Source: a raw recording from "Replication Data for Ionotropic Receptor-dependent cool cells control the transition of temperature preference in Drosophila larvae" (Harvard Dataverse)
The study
The authors ask whether a group of temperature-sensing neurons in the head of Drosophila larvae, the dorsal organ cool cells (DOCCs), has a part in the change of temperature preference during larval life. They compare early (72 h after egg laying) and late (120 h) third-instar larvae.

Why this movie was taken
It is one of 21 recordings made to measure DOCC calcium at the two ages during temperature cycles. This is a live 120 h larva, Ir21a-Gal4;UAS-GCaMP6m, held in PBS between slide and coverslip. GCaMP6m (grey, brighter when calcium rises) is expressed in the DOCCs, three per side, each with a dendrite bulb; not all need be in view, and nothing is labelled. Other background is probably autofluorescence. Each frame is probably a maximum projection of a confocal z-stack, so depth is lost. 88 frames, 2.34 s apart, 0 to 203.2 s; 0.298 µm per pixel. Nominal protocol: 26 °C for 30 s, then cooling towards 14 °C at 30-60, 90-120 and 150-180 s, each followed by 30 s of rewarming. The actual temperature trace is unknown and may be offset by several seconds. There is no motion correction: movement or focus shifts can also change brightness.

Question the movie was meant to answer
Does DOCC fluorescence change with temperature in a late larva, and if so, when and by how much?

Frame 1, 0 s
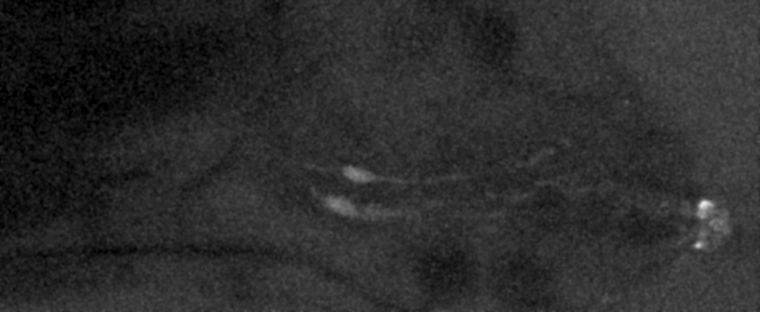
The larva senses cooling partly through its dorsal organ cool cells, bipolar neurons in a ganglion near the front of the head. Two cell bodies are identifiable here; a third may be out of view or overlapping. Each sends a thin dendrite forward toward the head tip, and a fainter process leaves the opposite pole, probably the axon heading to the brain. The dendrites end in bulbs that lie inside the larva rather than at its surface [PMC4851551], so the bright cluster at the very tip of the head is probably cuticle or other tissue and not the sensory endings.

In earlier work, these neurons needed the ionotropic receptors Ir21a, Ir25a and Ir93a to respond to cooling [PMC4851551, PMC5052030]. Cooling depolarizes them and raises calcium, while warming quiets them, so they signal temperature change to circuits that steer the larva. GCaMP6m reports that calcium with a lag, and part of the rise probably comes through voltage-gated channels. The experiment asks whether three coolings still drive this response at 120 h, when temperature preference has changed.

For now the neurons should be at their warm baseline, nominally 26 °C. Both somata glow only modestly above the surrounding tissue and their neurites are barely traceable, which fits low resting calcium. One frame cannot separate calcium from reporter level or focus, so this serves as the reference for later change.

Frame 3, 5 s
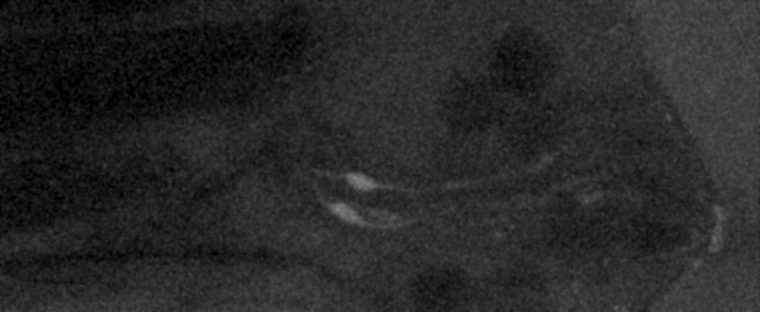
The cool cells stay at their warm baseline while the larva's head probably shifts or tilts in its mount. Both somata keep nearly the same GCaMP6m brightness and move only slightly, so there is no sign of a calcium response, as expected about 25 s before the first nominal cooling.

The tip cluster breaks up and fades within two frames, leaving a thin band along the now sharper head edge. A calcium fall would dim a structure without redrawing it, so movement through the imaged depth is the better explanation, and this supports reading the cluster as cuticle or other tissue at the tip. A better candidate for a dendrite bulb is the small swelling well behind the tip, at the end of the upper cell's dendrite. A second bright spot nearby lies on fine strands ahead of the dendrites and may not belong to a cool cell.

A dim oval just ahead of the lower soma, bordered by its dendrite, could be the third cool cell, though this is tentative.

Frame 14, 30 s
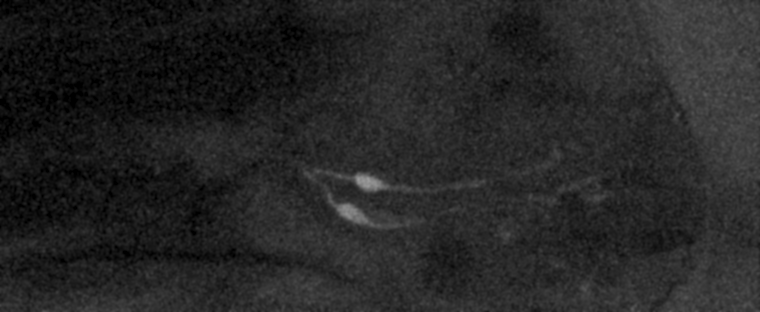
The two cool cells probably begin their first cooling response at the end of this interval. From 5 to 26 s both somata hold a steady, modest GCaMP6m level despite small head movements. By 30 s both are brighter, and the processes behind them, faint until now, stand out and converge, as expected of axons joining a common nerve. The dendrites near the somata also brighten.

Cooling would open the Ir-dependent channels in the dendritic endings, and the depolarization would then spread to soma and axon, probably admitting calcium through voltage-gated channels. That would explain why both cells change together. The timing matches the nominal start of cooling, though the real temperature drop may have come slightly earlier.

Surrounding tissue does not brighten, but its dark patches and the head edge change, so a focus shift may contribute. The distal swellings show no clear rise. The possible third cell stays dim, so it is either unresponsive so far or not a cool cell.

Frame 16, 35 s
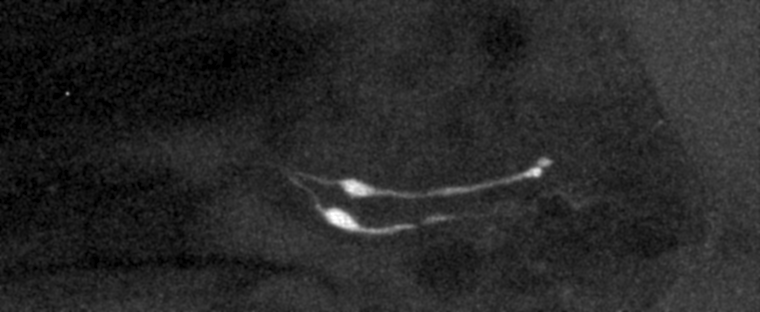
The cool cells are now in a strong calcium response, which supports reading the change at 30 s as its onset. Both somata brighten sharply by 33 s. By 35 s the lower one has climbed further, while the upper soma holds roughly level. The surrounding tissue does not brighten with them, so a general focus or illumination change cannot easily explain it, although the cells also shift rearward.

The upper dendrite now glows along its length to two small terminal swellings, dim at 33 s and bright at 35 s. These are good candidates for dendrite bulbs, where cooling is probably transduced; the second could belong to another cell. Their later brightening does not show that the signal starts in the soma, because the tips may have come into focus. The lower dendrite also brightens, but its outer part stays faint, perhaps outside the imaged depth. The axons brighten little.

The dim oval beside the lower soma vanishes between 30 and 33 s, dropping to the level of the tissue around it while its neighbours flare. A cool cell should not lose calcium on cooling, so if the oval is one, it has probably left the imaged depth. Its identity stays open, and a depth change accompanies this onset.

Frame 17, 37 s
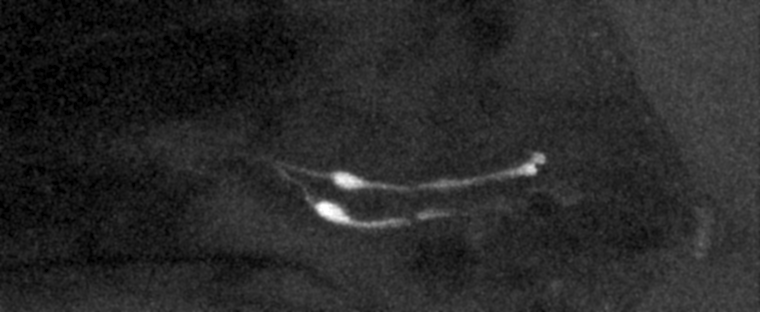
The cool cells keep calcium high as the first nominal cooling continues, but the fast rise is over. The lower soma brightens a little more, with its centre now close to the top of the display range, so clipping could hide further increase. The upper soma stays near its 35 s level. A plateau would fit calcium entry through depolarization-opened channels being nearly balanced by pumping and buffering, although slow GCaMP6m kinetics also smooth the signal.

The second terminal swelling becomes rounder and brighter, nearly matching its neighbour, which strengthens the case for two adjacent dendrite bulbs. With only one dendrite clearly reaching them, the second bulb's owner remains uncertain.

Both somata shift rearward by about 3–4 µm and the bulbs somewhat less, so the head is probably deforming or tilting. The break in the lower dendrite persists, with a weaker one at a similar level in the upper. Depth or movement during the stack explains this better than a local absence of calcium.

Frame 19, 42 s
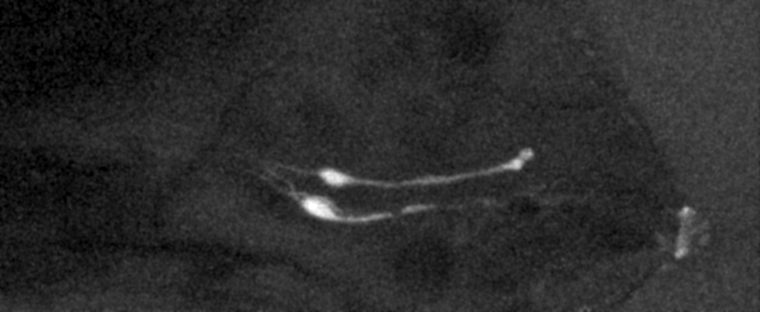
The cool cells hold calcium high through the middle of the first nominal cooling. Both somata and the paired bulbs stay about as bright as at 37 s, with no clear decline, although the lower soma is near the display ceiling and could hide a further rise. This fits continued depolarization under cooling, but slow GCaMP6m decay could also prolong the signal.

A third cool cell probably now shows itself. A second thin process emerges behind the lower soma at 40 s and is clearer at 42 s, running beside the first toward the common nerve, while a dimmer shoulder appears on the soma's front edge. Two overlapping cells would explain both, reviving the dim oval as a candidate; a branched axon or motion during the stack remains possible.

The somata, bulbs and head tip all shift rearward by roughly 5 µm, so the head is probably retracting. The tip structure sharpens as it moves, more consistent with a depth change than calcium.

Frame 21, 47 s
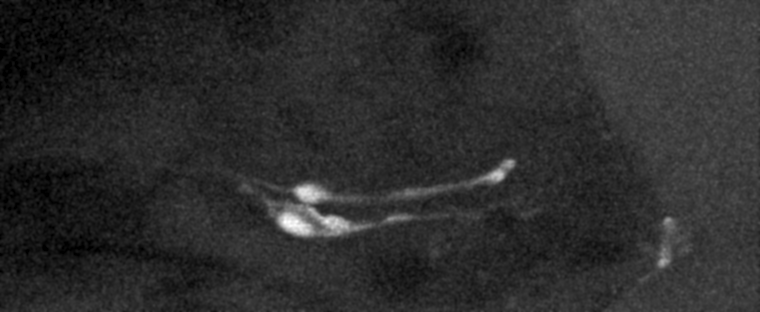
The third cool cell now declares itself, and it too carries a strong GCaMP6m signal during the first nominal cooling. The dim shoulder ahead of the lower soma swells at 44 s and by 47 s is a distinct soma, with a process running back past its neighbour toward the common nerve. That process is probably its axon, which makes a branched axon a weaker explanation for the second process seen at 42 s. Its dendrite seems to run forward with the lower cell's, so the two cannot be separated there.

In other work each ganglion holds two fast A-type cool cells and one B-type, which is the most anterior, has a shorter dendrite and usually responds more slowly [PMC11459462]. This soma is the most anterior of the three and brightens about 16 s after the other two, which rose together, so it is probably the B-type.

The delay cannot be taken at face value, however. The whole group moves rearward by about 8–10 µm, and the break in the lower dendrite nearly closes, so head retraction or tilt probably helped bring the cell into the imaged depth. Its calcium may have begun to rise earlier, unseen.

The other two somata and the paired bulbs stay bright, with no convincing decline, so high calcium persists in the cool cells.

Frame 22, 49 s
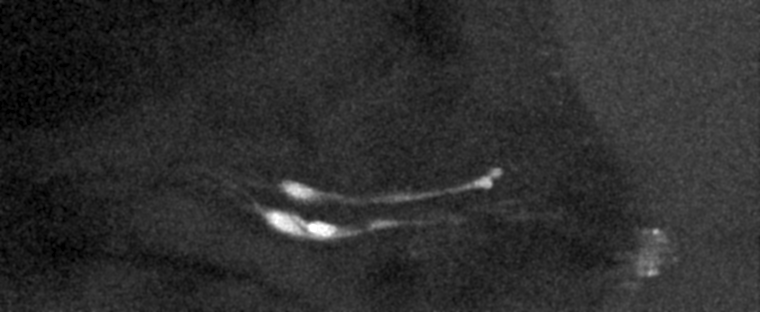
The third cool cell now matches or exceeds its neighbour in GCaMP6m brightness, so all three somata appear to hold high calcium late in the first nominal cooling. Its soma fills out into a compact oval near the display ceiling, and a thin process still runs back along its neighbour's flank, supporting a separate neuron with its own axon.

Its jump within one frame is probably mostly optical. The upper soma dims slightly, the axons behind the group fade, and the tip structure smears into a broad patch while everything shifts rearward by several micrometres. Changes in opposite directions fit a tilting head better than a shared calcium change, though a late rise in this cell alone cannot be excluded.

The paired dendrite bulbs remain bright but look smaller and more clearly separate, probably for the same reason. There is no coordinated fall yet, as would be expected if cooling, or the slow reporter decay after it, still sustains the signal.

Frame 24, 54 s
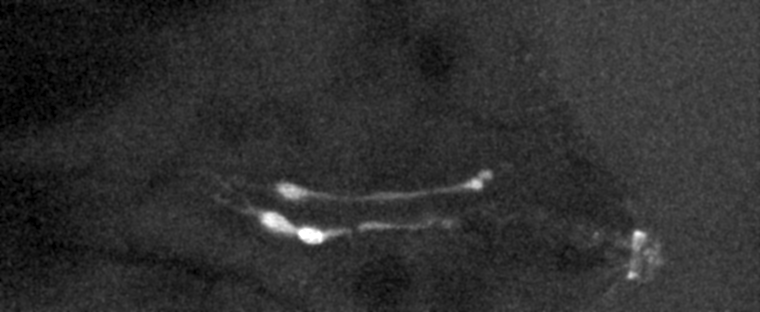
All three cool cells still hold high calcium near the end of the first nominal cooling, with no coordinated fall. The front lower soma, the third cell, stays near the display ceiling, while its rear neighbour changes little. The upper soma and its dendrite dim modestly. This could be the start of adaptation or recovery in one cell, but the head moves rearward again by 51 s and then nearly stops, so a depth change remains at least as likely.

The lower dendrite now ends in a small, dim swelling well behind the head tip, hinted at before and clearer from 51 s. It could be a third dendrite bulb, which would match three cells, though ownership of the three bulbs remains unresolved. Its appearance probably reflects tilt rather than late calcium entry.

The gap in that dendrite reopens as the head moves, with its two sides slightly offset. That supports movement or missing depth over a local calcium difference.

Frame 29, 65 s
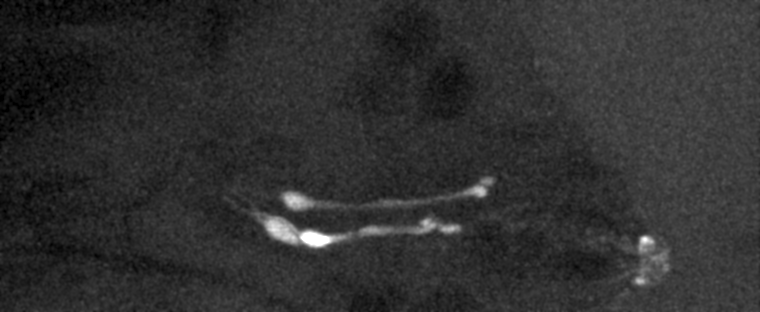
The cool cells have passed the nominal start of rewarming at 60 s without a shared calcium fall. The rear lower soma dims gradually from about 61 s, perhaps an early recovery as cold-driven channels close. Its front neighbour stays at the display ceiling, however, and the upper soma changes little. Slow calcium clearance and GCaMP6m decay, or a late temperature change, could delay the decline; clipping could hide one in the front cell.

The lower dendritic bundle now shows two terminal swellings, one slightly behind the other, distinct from 61 s and clearer by 65 s. Two overlapping dendrites, each with its own bulb, would fit the two lower somata. I previously proposed only one bulb here; with three cells, the upper pair may instead be parts of one ending. As the head drifts slightly forward and sideways and the gap in the lower dendrite narrows, tilt probably explains this better than new calcium entry.

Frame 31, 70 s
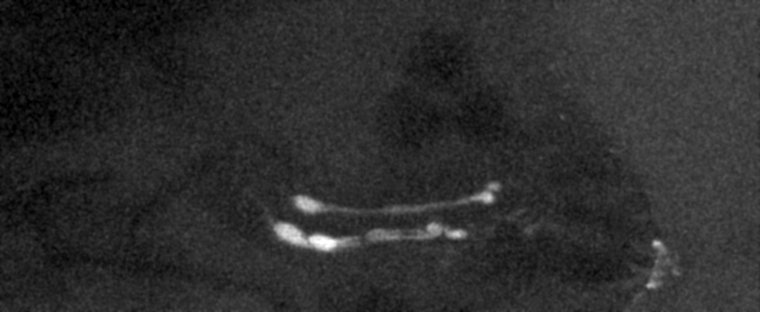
The cool cells still show no shared calcium fall about 10 s after the nominal start of rewarming. The front lower soma drops from the display ceiling by 70 s, which could be the start of its recovery. However, its rear neighbour becomes slightly brighter and more compact, and the upper soma and the bulbs barely change. Meanwhile the whole group slides forward by several micrometres and the axons fade, so tilt could explain these opposite changes. The rear cell's dimming at 65 s therefore looks less like early recovery. Calcium may be clearing slowly, or the tissue may still be cool.

The lower bundle now resolves into two dendrites: two strands leave the front soma at 68 s, and by 70 s parallel strands also run farther out toward the paired swellings. This strengthens the case that the two lower neurons each send their own dendrite to a separate bulb. The rear bulb also rounds up, probably as it turns into better view.

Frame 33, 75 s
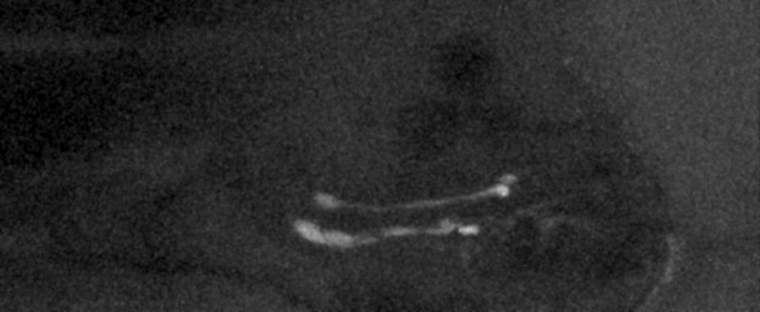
The cool cells now show their first shared fall in GCaMP6m signal, probably the start of recovery from the first cooling. All three somata dim step by step from 70 to 75 s, about 12-15 s after nominal rewarming began. The front lower soma loses most, dropping well below the display ceiling, the upper one also fades clearly, and the rear lower one falls least. Warming should close the cold-driven channels, letting pumps and exchangers clear calcium, with reporter decay slowing the visible fall.

The surrounding tissue does not darken to match, but depth still contributes: the group slides forward by several micrometres, the head-tip structure fades to a thin band, and the two lower dendrites merge again into one strand. The front lower bulb and the brighter upper bulb stay bright while the somata dim. Small endings would usually clear calcium quickly, so tilt probably explains part of this contrast, though lasting calcium in the bulbs is possible.

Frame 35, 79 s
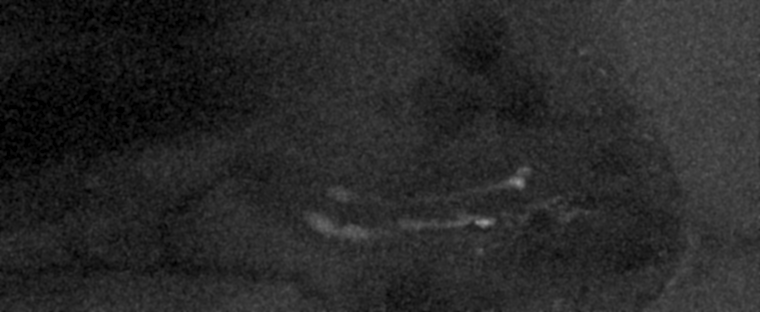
The cool cells continue recovering from the first cooling, now about 20 s after nominal rewarming began. All three somata dim again at each step, and the rear lower cell, which had lagged, now falls clearly too. By 79 s they stand only modestly above surrounding tissue. Since the somata barely advance between 77 and 79 s yet keep dimming, sliding within the plane cannot explain the loss. It fits closed cold-driven channels, with calcium extrusion and GCaMP6m decay setting the pace.

The bulbs now dim as well, which weakens the idea of lasting calcium there, although they remain brighter than the somata.

Depth probably exaggerates the somatic fall. The soma outlines soften, the dendrite portions nearest them almost vanish, and fine strands ahead of the bulbs become clearer, as if the ganglion were leaving the imaged depth while more anterior tissue enters it. The somatic brightness is therefore not yet a reliable measure of return to baseline.

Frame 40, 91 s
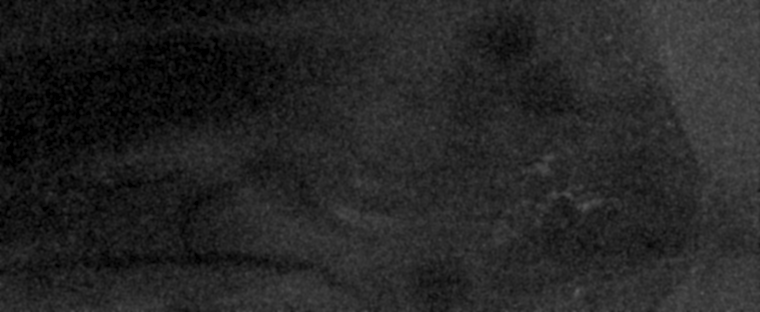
The cool cells have nearly finished their fall from the first cooling response, probably as rewarming keeps the cold-driven channels closed and pumps clear the remaining calcium. All three somata dim gradually from 79 s and are only faint smears by 91 s, the upper one almost lost. The dendrites fade with them, and the bulbs now drop steeply too: the lower bulb merges into the background, while the upper pair stays just traceable. This further weakens the idea of lasting calcium in the endings.

The fine strands ahead of the bulbs keep roughly their brightness, which argues against a general loss of light. They are therefore probably not reporting this calcium signal, though they may lie at another depth.

The somata are now far fainter than at the initial warm baseline, at less than a quarter of their earlier height above the tissue. Forward drift alone does not explain this, because the cells lie about where they did at 25-28 s, when they were clearly visible. Two other 120 h recordings also fall below their starting level after this rewarming. Warming probably pushes calcium below its resting level here, although the blurred outlines mean that a focus change shared between recordings could contribute. No second response is visible yet, only about 1 s after cooling nominally resumes.

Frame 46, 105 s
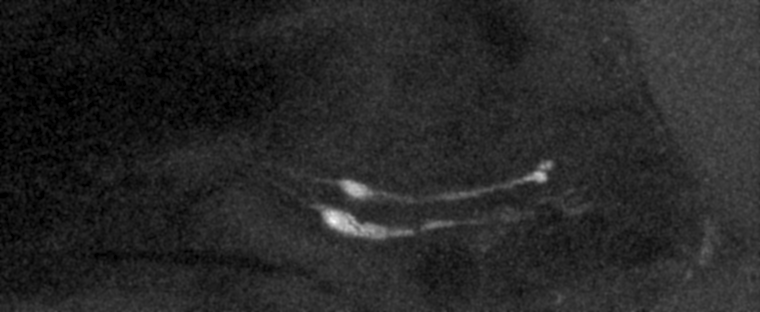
The cool cells mount a second strong calcium response, so the first did not exhaust or fully desensitize them. Their somata stay faint until 96 s, then at 98 s two light up with their axons and inner dendrites, brighten again by 100 s and level off. Cooling has probably reopened the Ir-dependent channels. The onset falls about 8 s after nominal cooling, against almost none in the first cycle, so either the true cycle is offset or the cells respond later. Both somata peak about a quarter to a third below their first peak, which could mean partial adaptation, a milder temperature drop or a different depth.

Between 96 and 98 s the somata barely move and the fine strands ahead keep their brightness, so calcium best explains the jump.

The upper bulbs brighten only at 100 s, and the third cell emerges beside its neighbour at 103-105 s as the group moves rearward. This order resembles the first cycle, which fits either a slower third cell or head movement that accompanies cooling and still biases brightness.

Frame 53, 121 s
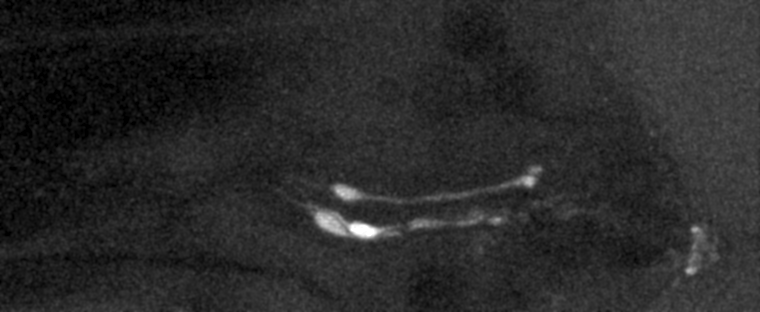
The cool cells sustain their second response to the nominal end of cooling at 120 s, about 23 s after its onset. The upper soma and its bulbs stay nearly level, and the rear lower soma dims only slightly, so calcium entry probably still roughly balances clearance, with slow GCaMP6m decay smoothing the signal. There is little sign of strong adaptation.

The third cell again changes most. It brightens by 107-110 s, dips slightly at 112 s, then climbs again to the display ceiling at 121 s, with its probable axon visible along its neighbour's flank. This late peak repeats the first cycle, as slower calcium entry in a B-type cell would. At 121 s its dendrite brightens, and the lower bulbs and a forked strand ahead of the soma appear with it, while the two neighbouring somata barely change or move. A rise confined to this cell would explain that, but the head-tip structure brightens in the same frame, so tilt remains possible. The fork again fits two dendrites running together.

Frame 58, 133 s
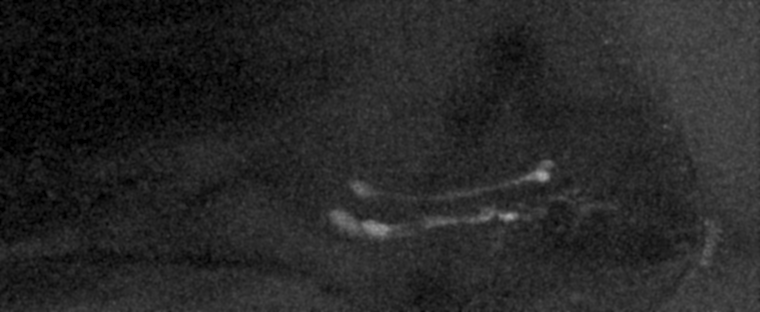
The cool cells now recover from their second response. All three somata hold high calcium to about 126 s, then fall together. The front lower soma leaves the display ceiling at 128 s, the others dim clearly by 131 s, and the steepest shared loss comes by 133 s. Cold-driven channels have probably closed with rewarming, leaving pumps and exchangers to clear the calcium.

The fall starts about 8 s after nominal rewarming, matching the 8 s delay at onset. The high phase therefore lasted about 30 s, close to one cooling step, which favours a temperature cycle running late over slow cells. This fall also follows the first by roughly 60 s, one full cycle.

The bulbs stay bright while the somata fade, as they did at 75 s. Again the group slides forward by several micrometres, the axons vanish and the head-tip structure thins, so tilt probably exaggerates the somatic loss. Lasting calcium in the bulbs remains possible but unproven.

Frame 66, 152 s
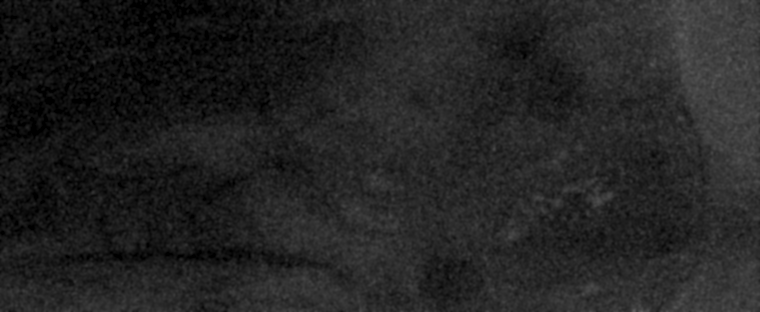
The cool cells complete their recovery from the second response, probably because continued rewarming keeps the cold-driven channels closed while pumps clear the remaining calcium. All three somata dim steadily to about 142 s, then more slowly into faint smears by 149-152 s, an unhurried decay partly set by GCaMP6m. The bulbs follow, still bright at 135 s but faint by 145 s, and both groups are lost by 152 s. Lasting calcium in the endings therefore now looks unlikely beyond a short lag.

The fine strands ahead of the bulbs persist, so illumination has not simply fallen. As at 91 s, the somata sink well below their initial baseline, which fits rewarming driving calcium under its resting level. The group again drifts forward by a few micrometres, however, and the head-tip band disappears, so lost depth may deepen the fall.

No third response is visible about 2 s after nominal cooling. That is expected if the cycle still runs roughly 8 s late, which would place the next onset near 158 s.

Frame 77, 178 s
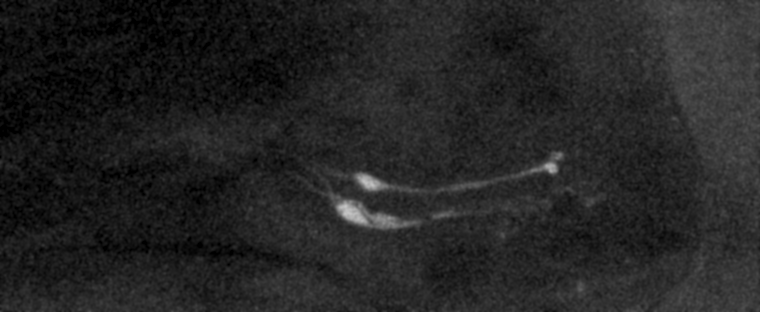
The cool cells mount a third strong calcium response, so repeated cooling still drives them, although their peak keeps shrinking. The somata are almost lost at 156 s, appear as faint smears with their axons at 161 s, brighten sharply by 163 s, climb further by 168 s and then level off. The upper soma now reaches only about two-thirds of its first peak, as partial adaptation, a milder cooling, bleaching or depth could each explain. The somata barely move between 161 and 163 s and the fine strands ahead do not brighten, so calcium entry through reopened cold-driven channels best explains the rise.

The onset comes about 11-13 s after nominal cooling, later than the 158 s I predicted, so my fixed 8 s offset looks wrong. Two other 120 h larvae in this data set reach half-height at nearly the same three times, about 31, 97 and 164 s. The growing delay therefore probably comes from the temperature cycle they share rather than from fatigue in this animal.

The upper bulbs again brighten after the somata. The third cell emerges last, dim at 168 s and stronger through 178 s, with its process along its neighbour's flank. Because the group now shifts by less than about 1 µm, slower calcium entry in this cell, as expected of a B-type, gains support, though an unseen depth change remains possible.

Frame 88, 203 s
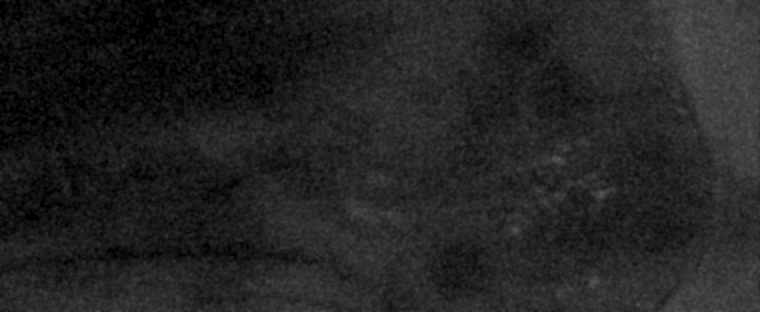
The cool cells recover from their third response, probably because rewarming closes the cold-driven channels again and pumps clear the calcium. All three somata are still bright at 187 s, have dimmed together by 192 s and are faint smears by 203 s. The upper bulbs again lag, still bright at 194 s but nearly lost at the end, while the strands ahead persist. A forward drift of about 3 µm may deepen the somatic loss.

The third cell peaks late again, doubling between 180 and 185 s, when it touches the display ceiling as its dendrite brightens and a lower bulb emerges. Its neighbours hold level, the somata barely move and the head-tip structure does not change, unlike at 121 s. A late calcium rise in this cell is therefore now the better explanation, although the axons fade by 187 s, so some change of depth remains possible.

The three falls come roughly 60 s apart, while the onsets came later each cycle, so the response at half height shortens from about 42 to 33 to 26 s. That weakens my idea of a longer cycle. Two other 120 h larvae show the same late onsets and shortening, so the real temperature steps probably shortened.

In this larva, three nominal coolings thus evoke three reversible calcium responses. Their true size stays uncertain because of clipping and depth changes.

